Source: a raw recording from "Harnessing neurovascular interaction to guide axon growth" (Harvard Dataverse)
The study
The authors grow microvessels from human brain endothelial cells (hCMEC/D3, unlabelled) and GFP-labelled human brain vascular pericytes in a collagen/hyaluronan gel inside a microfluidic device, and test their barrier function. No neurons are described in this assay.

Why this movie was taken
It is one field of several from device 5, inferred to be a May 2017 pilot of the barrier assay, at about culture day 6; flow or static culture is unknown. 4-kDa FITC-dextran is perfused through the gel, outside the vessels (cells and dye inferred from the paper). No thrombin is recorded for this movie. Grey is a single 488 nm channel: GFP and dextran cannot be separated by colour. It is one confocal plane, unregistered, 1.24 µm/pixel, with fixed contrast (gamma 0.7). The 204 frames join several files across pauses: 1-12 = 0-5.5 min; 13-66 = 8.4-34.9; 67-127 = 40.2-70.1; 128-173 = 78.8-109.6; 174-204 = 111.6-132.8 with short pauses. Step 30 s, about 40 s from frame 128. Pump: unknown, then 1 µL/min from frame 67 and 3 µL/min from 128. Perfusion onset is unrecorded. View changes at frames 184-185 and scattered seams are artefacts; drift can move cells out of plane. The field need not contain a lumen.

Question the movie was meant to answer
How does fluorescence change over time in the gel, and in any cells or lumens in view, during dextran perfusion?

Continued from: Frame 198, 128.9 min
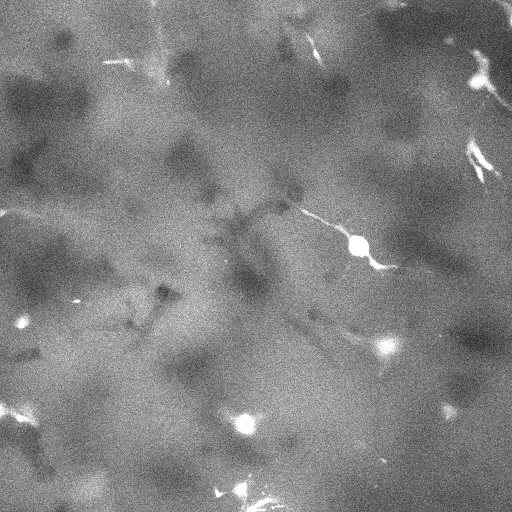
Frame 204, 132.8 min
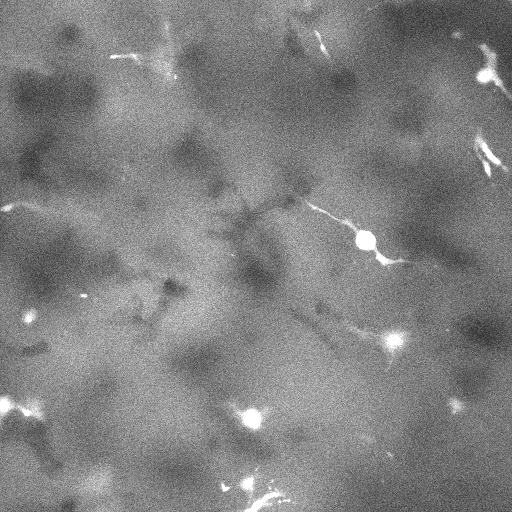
Dextran in the matrix is steady over these four minutes: the left and right gel neither rise nor fall measurably. Other fields of the device level off at the same time, so delivery and loss have probably come into balance across the gel, or supply has stopped changing. The right side, especially the upper right corner, remains dimmer. Left and right have both roughly doubled since just before the surge, so this lasting difference may be a steady gradient, or denser or deeper gel, and not only gel still waiting to fill.

The excluding structures hold at roughly half the signal of their surroundings. The branching streak near the central pericyte stays dark, which suits a spread unlabelled endothelial cell or a thin vessel segment. The rounded body near that pericyte's arm tip persists, with a slightly brighter centre again, so it is a stable object whose outline varies with focus. No continuous walled lumen resolves. The signal inside these structures cannot be separated from blur of dyed gel above and below, so the movie supports persistent local dye exclusion without testing tight junctions.

The pericytes keep their bodies and main arms. All shift together by about 10 µm, while the hazy cell's leftward arm becomes more beaded, which fits continuing stage and focal drift better than migration or fragmentation.

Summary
Dextran supplied outside the vessels should diffuse through the gel and be excluded by intact cells and tight lumens. In this field the matrix stays at its starting darkness until about 13-15 min by the recording log, then brightens smoothly, without a front, left before right. The rise is nearly linear from about 26 to 117 min and does not change pace when the recorded pump setting goes from 1 to 3 µL/min. From about 118 min delivery speeds up more than tenfold; gel signal slightly more than doubles everywhere within about 11 minutes, left about three minutes before right, and levels off from about 129 min. A few small steps shared by the whole field are detector offsets, not dye. One frame (118.5 min) shows another view; every other frame is the same field, with drift and some seams.

Unlabelled structures stay at roughly half the signal of the gel throughout. Pericyte bodies and thick arms persist while fine branches disappear.

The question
The movie answers this partly. Gel fluorescence climbs from near darkness, through a slow ramp, to a late surge and a plateau. Three other fields of the same device show the same acceleration and plateau, so the time course reflects supply to the whole gel rather than local cells or focus. Dark structures brighten in proportion to the gel, which supports local dye exclusion, but their absolute signal also rises, and blur from dyed gel above and below cannot be separated from partial entry. Pericyte interiors cannot be judged, because GFP and dextran share one channel and the brightest bodies are saturated. No continuous walled lumen is resolved, so vessel leakage and tight-junction sealing remain untested.

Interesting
First, delivery surges at about 118 min, some 40 minutes after the recorded step to 3 µL/min. Confidence is high that dye rose: regions brighten at different times, which a gain change would not do, and other fields agree. The cause is unknown; an unrecorded change at the inlet, or flow breaking through the gel, is a guess. Inlet and pressure records, and flow steps in a cell-free gel, would test it.

Second, a dark branching streak ends in a small dark body near the central pericyte's upper arm tip, beside a rounded body about 15 µm across that at times looks like a ring with a brighter centre. A rounded endothelial cell or a narrow vessel in cross-section could look like this. The visible arm stops about 10 µm short, so contact is not shown in this plane. Confidence is low; an endothelial marker such as CD31, with z-stacks, would test both lumen and contact.

Third, the central pericyte goes from many fine branches to two main arms, and its neighbour's fan becomes two prongs. Part of the loss coincides with a sudden shift of about 7 µm near 70 min, which favours a focal change. But branches were already fading and breaking into beads while cells moved sideways by only about a micrometre, cells dimmed unequally, and pericytes in another field lost branches too. Bleaching, slow axial drift and real beading or retraction therefore remain open. Volume imaging with a spectrally separate membrane dye, with and without illumination and dextran, would separate these.

